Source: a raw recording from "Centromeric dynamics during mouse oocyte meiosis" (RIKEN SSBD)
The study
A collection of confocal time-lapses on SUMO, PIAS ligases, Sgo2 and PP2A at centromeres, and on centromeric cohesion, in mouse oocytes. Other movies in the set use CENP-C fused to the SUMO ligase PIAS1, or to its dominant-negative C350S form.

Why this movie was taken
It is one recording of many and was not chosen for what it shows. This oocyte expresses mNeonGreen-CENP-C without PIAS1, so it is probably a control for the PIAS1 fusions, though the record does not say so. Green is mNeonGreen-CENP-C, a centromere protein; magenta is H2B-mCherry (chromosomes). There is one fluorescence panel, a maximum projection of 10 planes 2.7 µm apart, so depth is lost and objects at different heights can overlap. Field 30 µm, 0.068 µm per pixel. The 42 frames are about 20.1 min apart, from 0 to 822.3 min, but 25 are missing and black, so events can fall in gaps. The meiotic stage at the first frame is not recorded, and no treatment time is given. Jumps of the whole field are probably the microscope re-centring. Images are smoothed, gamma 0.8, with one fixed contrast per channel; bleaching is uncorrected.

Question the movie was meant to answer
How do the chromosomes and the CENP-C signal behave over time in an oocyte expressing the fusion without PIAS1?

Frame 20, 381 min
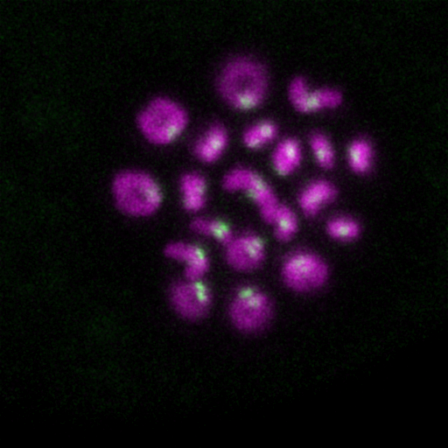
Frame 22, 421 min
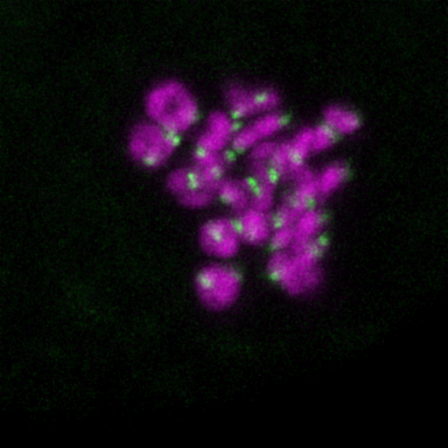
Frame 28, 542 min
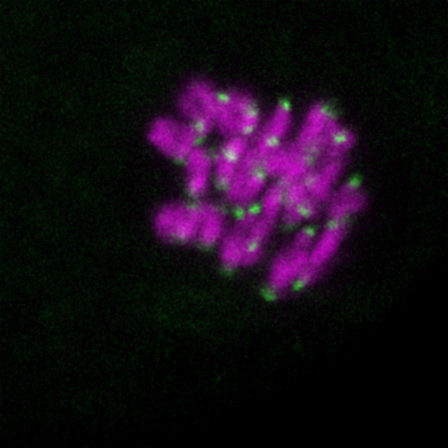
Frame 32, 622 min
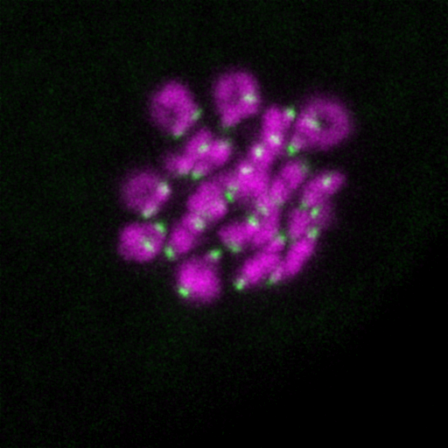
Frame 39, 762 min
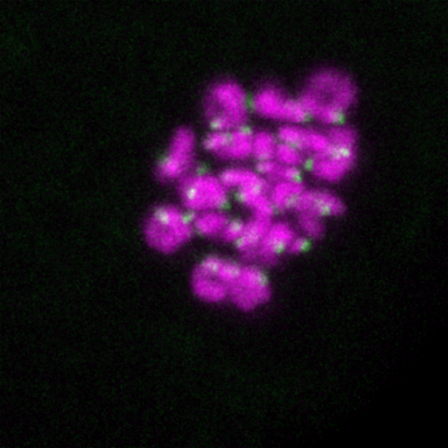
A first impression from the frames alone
Homologs stay joined to 13.7 h although the bivalents look bi-oriented, stretched and mostly congressed. Frames: about 20 bodies at 381 min. The clearest bivalents carry CENP-C 4.5-5 µm apart at 542 min and 4-5 µm apart at 822 min, in an array about 13 µm long, and no two homolog sets appear. Established: anaphase I was reported 7-9 h after envelope breakdown elsewhere (PMC6168559), and a few poorly aligned bivalents seldom hold the mouse meiosis I checkpoint (PMC3898714). Inference: meiosis I is delayed or arrested after tension is established. Three other CENP-C oocytes in the set stay joined too, while single oocytes with the PIAS1 and C350S fusions show two sets, so light alone is a weaker explanation than CENP-C fusion dose, genotype or an unrecorded drug. Excess CENP-C might alter APC/C or checkpoint recruitment at kinetochores, or cleavage of arm cohesin might be blocked. The two predict opposite securin behaviour.

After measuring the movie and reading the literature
Egg-cell chromosomes stay paired far too long
In four of four filmed mouse egg cells carrying a tagged centromere protein, the paired chromosomes had still not separated more than 13 hours after the nucleus broke down, while two of two cells carrying that protein joined to a SUMO enzyme had separated theirs by about 7 to 9 hours; the films cannot tell why.

In mouse oocytes the first meiotic division normally separates homologous chromosomes about 7-9 h after the nuclear envelope breaks down (PMC6168559). In this oocyte chromatin is already condensing at the first frame, yet the homologs are still joined at the last, 13.7 h later.

The cause could not be tested: there is no securin, cyclin or checkpoint marker, no uninjected sibling and no dose record. What is seen is as follows.

One chromosome array appears in all ten frames viewed from 361 to 822 min. An overlooked anaphase is excluded by three measures taken together: H2B area does not fall (107-143 µm2, against drops to 64-98 and mostly 58-79 in two dividing oocytes); no gap splits the chromatin, against 3-15 µm in dividing cells; and CENP-C spots lie 3.2-5.6 µm apart with H2B continuous between 8 of 9 hand-chosen pairs. The projection could hide sets stacked end-on in one frame, but not in later side-on views; black gaps could not hide a lasting separation.

It repeats in 3 of 3 other CENP-C oocytes, over two dates, until 13.4-14.5 h after breakdown. In L14 a spindle lies beside the cortex without dividing; its chromatin area shrinks, but gradually. Two of two fusion oocytes from the main movie's date separate at about 7 h (C350S) and by 8.7 h (PIAS1). Light or culture alone is therefore a weak account, but 4/4 against 0/2 is only P = 0.067, and two fusion movies were left unopened.

A block or long delay in meiosis I is well founded for these four oocytes. That it comes after full tension is not: edge bivalents cannot be judged, and end-to-end distances are shorter than in the C350S oocyte just before anaphase (6.8-8.5 µm, four hand pairs). A checkpoint signal from weakly stretched bivalents remains open.

Excess CENP-C is the leading inference (at most 0.4). The main movie's CENP-C signal over noise exceeds that of the dividing oocytes, but arrested L14 falls within their range. Against CENP-C labelling as such, 2mEGFP-CENP-C oocytes at RIKEN were tracked through anaphase I, 167 from young mice (PMC4507009). Dose, tag, genotype, batch or an unrecorded treatment would have to differ.

The source paper was not found in open text. Metaphase I arrest after disturbing kinetochore or APC/C proteins is common; what is left as new is arrest in four oocytes given added CENP-C. Securin or cyclin B1 with Mad2, across doses and uninjected siblings, would decide. Practically, these four oocytes cannot serve as controls for events after anaphase I.

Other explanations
1. Unrecorded deliberate arrest, genotype or batch difference in the CENP-C group: 0.25. For: 4 of 4 behave alike and neither drug nor genotype is recorded. Against: two dates are represented, and an arrested control would not suit a segregation assay (inference).
2. Checkpoint kept on by some mis-attached or weakly stretched bivalents, from whatever cause: 0.2. For: edge bivalents not clearly bi-oriented; end-to-end distances shorter than in the C350S oocyte; one bivalent supports the checkpoint in half-sized oocytes (PMC3220673). Against: rare misaligned bivalents are said not to affect meiosis I (PMC3898714). It can be the route by which the leading cause acts.
3. Cohesin not cleaved despite APC/C activity, as with excess cohesion reported in juvenile mice (PMC13192740, abstract only): 0.1. Untested, no securin or cyclin marker.
4. Chance, handling or poor oocytes: 0.05-0.1. The 4/4 against 0/2 split gives Fisher P = 1/15 = 0.067. Light or culture alone is weakened by two dividing oocytes from the same date, though their light dose may have differed.
5. Projection or excerpt artefact: below 0.03. A maximum projection could hide two sets stacked end-on in a single frame, and black gaps could hide the moment of anaphase, but homologs would not rejoin afterwards; side-on views to the last frame with H2B continuous between CENP-C spots argue against both. L14 and L15 have only 2 and 1 black frames.

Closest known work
Nearest opened: PMC4507009 (opened). 2mEGFP-CENP-C and H2B-mCherry mRNA in BDF1 mouse oocytes at RIKEN; 167 young and 275 aged oocytes tracked to anaphase I. Same probe family, opposite outcome; tag and perhaps dose differ, and oocytes that failed to divide may have been left out of that data set. What is left as new: 4 of 4 oocytes with mNeonGreen-CENP-C not dividing, cause unknown.
PMC7868151 (opened passages): immunising mice with CENP-C lowered polar body extrusion to 52.7% from 77.9%; same protein and stage, but antibody and less CENP-C, and only a partial effect.
PMC6168559 (opened passages): normal anaphase 7-9 h after breakdown.
PMC3898714 (opened): control polar body at 9 h 22 min; arrest with univalents, not with congressed bivalents.
PMC3220673 (opened passages): one bivalent restores normal timing in half-oocytes.
PMC8282184, PMC9890537, PMC8586017 (abstracts only): metaphase I arrest after losing Cdc5L, Septin 9 or CENP-V; same outcome by depletion.
PMC13192740 (abstract only): excess cohesion in juvenile mice can make the first division fail.

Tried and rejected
Undetected anaphase with one set out of frame: rejected for the main movie by area, gap and spacing together. Area alone: not diagnostic in L14, where it falls to 85-103 µm2. Gap alone: blind to end-on views. Rising H2B intensity: unusable alone, it rises in dividing oocytes too. CENP-C spot counts: too sensitive to noise to count kinetochores. CENP-C dose: not measurable, contrast is set per movie; signal over noise was compared instead and L14 goes against it. 'Tension fully established': not upheld, spacing is below that in the one oocyte seen just before anaphase.

